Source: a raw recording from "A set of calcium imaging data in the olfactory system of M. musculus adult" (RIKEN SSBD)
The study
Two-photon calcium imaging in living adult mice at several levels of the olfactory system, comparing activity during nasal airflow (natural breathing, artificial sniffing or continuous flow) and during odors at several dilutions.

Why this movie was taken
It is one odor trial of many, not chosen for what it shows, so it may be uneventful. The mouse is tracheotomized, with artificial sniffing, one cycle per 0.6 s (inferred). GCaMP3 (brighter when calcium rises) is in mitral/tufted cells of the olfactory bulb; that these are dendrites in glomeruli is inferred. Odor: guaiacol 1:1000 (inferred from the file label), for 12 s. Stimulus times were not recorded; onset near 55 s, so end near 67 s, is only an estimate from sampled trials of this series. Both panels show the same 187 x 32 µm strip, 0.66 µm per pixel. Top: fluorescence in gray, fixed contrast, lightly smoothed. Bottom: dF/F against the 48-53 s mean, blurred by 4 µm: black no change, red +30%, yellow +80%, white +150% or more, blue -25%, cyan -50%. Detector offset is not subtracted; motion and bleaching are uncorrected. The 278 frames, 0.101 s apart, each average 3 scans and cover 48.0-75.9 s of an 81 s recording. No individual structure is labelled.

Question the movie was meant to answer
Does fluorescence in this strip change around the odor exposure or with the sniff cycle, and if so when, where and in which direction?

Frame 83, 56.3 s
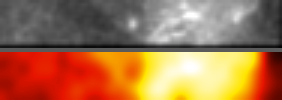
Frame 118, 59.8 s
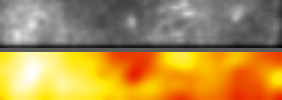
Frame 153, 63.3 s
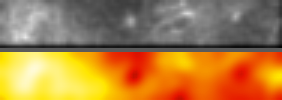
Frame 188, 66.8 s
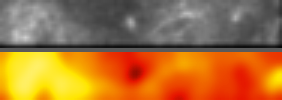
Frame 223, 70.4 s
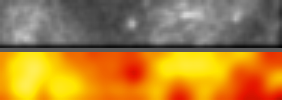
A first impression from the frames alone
The phase offset between the two glomeruli drifts steadily in one direction for about 20 s. Earlier measurements in this movie show the first glomerulus peaking about 0.25 s before its neighbor (56-60 s), then 0.20, 0.16, 0.14 and finally 0.13 s before it. Equivalently, its lag grows from 0.35 to 0.47 s. Before the odor it lagged by only 0.08 s. The notes treat the offset as fixed, but the successive values are monotonic. The drift continues past the estimated odor end, so it could be a slow relaxation of input timing toward the resting order, through receptor recovery, fading inhibition or falling odor concentration. If the first does lead, odor would transiently reverse the order of the two output channels and the order would then drift back. Which branch (lead or lag) applies is inference. Falling mean fluorescence could bias peak times through GCaMP3 nonlinearity, and the last steps are small compared with the frame interval.

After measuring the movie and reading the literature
One glomerulus's sniff timing slides during odor exposure
In one imaged spot of a mouse's olfactory bulb, the timing of one odor-responding unit within each artificial sniff slid by about 0.14 seconds relative to its neighbor while guaiacol was present, then stopped, in all four recordings examined.

What fails first. The claim of a steady drift for about 20 s that continues past the odor does not hold: from 11 to 17 s after response onset the lag changes by -0.006 s on average, upward in only 1 of 4 trials [30]. The direction (growing delay or shrinking advance) cannot be settled without an airflow trace, and the source paper could not be opened.

What holds. Two adjacent territories of mitral/tufted dendrites, presumably two glomeruli, respond differently to guaiacol: the right jumps within a sniff and declines, the left climbs over about 3 s and stays high [5]. Both ripple at the artificial sniff rhythm, 1.664 Hz [7]. During odor, the left one's lag behind the right grows from about 0.32 s to about 0.46 s in 4 of 4 trials (mean shift 0.136 s, p=0.001); leaving out the rising phase it still grows in 4 of 4 (0.054 s, p=0.007) [30]. These are repeats in one field with one odor, so nothing is claimed beyond this pair. The left territory moves; the two halves of the right one agree within 0.009 s throughout [30], and it barely shifts on the sniff clock [7].

Could the processing produce it? Fixed-phase ripples on the real slow trend are recovered flat [16]. Saturation [16] and level-dependent indicator decay with three-scan averaging [30] move phase by at most 0.01 s. Equal mean fluorescence gives 0.32 s early and 0.45 s late [13]. Undoing the display gamma changes nothing [30]. Trials sampling different sniff offsets agree [7]. Motion is negligible [16].

What it may be. Waveforms pooled over trials show the left cycle moving later on the sniff clock, with an early shoulder fading, while the right changes little [20]. Adaptation-type loss of the early part of the response, or changing inhibition, fits best; this is inference. Against it, the ripple grows while it is retimed [7], unlike published adaptation, and an antiphase component tied to the right glomerulus removes about a third to two thirds of the misfit, with a coefficient that varies between trials [16].

Relaxation toward resting order is weakly supported. The shift stops, short of rest, at about odor end [30]. On the sniff clock the left glomerulus ends farther from its resting phase than just after onset [20]; measured against its neighbor, the distance is about unchanged. The ripple nearly vanishes at the switch [20], leaving the branch open.

Nearest paper opened: adaptation delays mitral/tufted excitation by a median 4 ms, 15-24 ms for sharp responses [24]. What may be new is the size and confinement to one of two neighbors. Other odors, blanks, unaveraged scans and airflow would test it.

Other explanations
The first two overlap the best account.
1. Two summed components: one near antiphase to R (R-locked inhibition?) plus a growing lagged one, about 30%. For: subtracting an antiphase R-proportional term lowers fixed-phase chi-square from 129/193/106/67 to 49/95/39/42 [16]; L falls as R rises [20]. Against: misfit stays far above 12-13 points and the coefficient ranges .15-.39.
2. Relaxation back toward resting order (first reader), about 20%. For: on the lead branch the change is toward rest; odor-evoked phase advance in mitral cells is published [29]. Against: it stops, short of rest, when odor ends [30]; L's own sniff-clock phase is near .19 s at rest, .32-.36 s at 1-3 s and about .48 s late, i.e. farther from rest on the circle [20]. Measured against R instead, circular distance from rest starts near .24 s and ends near .24 s, neutral between branches. The ripple nearly vanishes (2% of baseline) at the switch [20], so the branch cannot be decided; an airflow trace is needed.
3. GCaMP3 level or kinetics, about 4%. Mean L dF/F about 1.0 gives lag .32 s at 2.1 s and .45 s at 17.1 s in the main movie [13]. Simulations with saturation [16] and with level-dependent decay (.2-.8 s either direction, and .1-1.5 s) [30] shift phase by at most .01 s. GCaMP3 itself was not fitted.
4. Detrending, under 2%: surrogates with a fixed phase come back flat within .01 s [16].
5. Sampling, averaging or display, under 3%: three-scan averaging is in the simulation [30]; four trials sample the sniff at different offsets yet agree [7]; gamma makes no difference [30]. Some saturated pixels occur in R (42-62 frames) and in L of trial 26 only (17 frames); the other three trials drift with none in L [30].
6. Motion or spill, under 3%: sniff-rate spot displacement at most .27 enlarged pixel, about .06 µm [16]; positive spill would pull L toward R's phase.

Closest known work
Nearest opened: PMC4672005 [18,21,24], awake mice, spikes: mitral/tufted excitation is delayed from sniff 1 to sniff 7 by a median 4.1 ms (sharp responses 15.3 ms by cross-correlation, 23.9 ms directly), like dilution. Same: later response with repeated sniffs. Left as new: a shift of about .14 s over about 9 s in one glomerulus with its neighbor fixed, growing ripple, fixed artificial sniff.
PMC8059884 (passages [19]): glutamate input facilitates, adapts or is suppressed over successive inhalations and patterns decorrelate. Differs: amplitude, not sniff phase, in passages read.
PMC7378796 (passages [29]): sniff-locking and phase advance of mitral cells with odor. Differs: no drift over an exposure in passages read.
PMC6597857 (keyword passages only [28]): inhalation-linked latencies under artificial inhalation; drift not found.
PMC3610170 (keyword passages only [26]) and PMC9008203 (opened, no keyword match [25]): nothing on drift found.
Abstract only: PMC4585128, PMC6306510, PMC6325545.

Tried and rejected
Rejected as causes: detrending bias, motion, saturating indicator [16]; level-dependent kinetics, gamma, scan averaging, sub-regions of L with different timing [30]; aliasing (four sampling offsets [7]). Partial only: antiphase-R mixture [16]. Replaced: single-trial folded waveforms, about 6 phases per sniff [10], by waveforms pooled over four trials [20]. Failed: the 4 s window slope fit [13]. Not used: windows centered 1.5 s after onset (errors .026-.040 s) [7]. Could not be run: absolute airflow phase, unaveraged scans, fluorescence after 75.9 s, blank or other odor in this field, measured stimulus end.

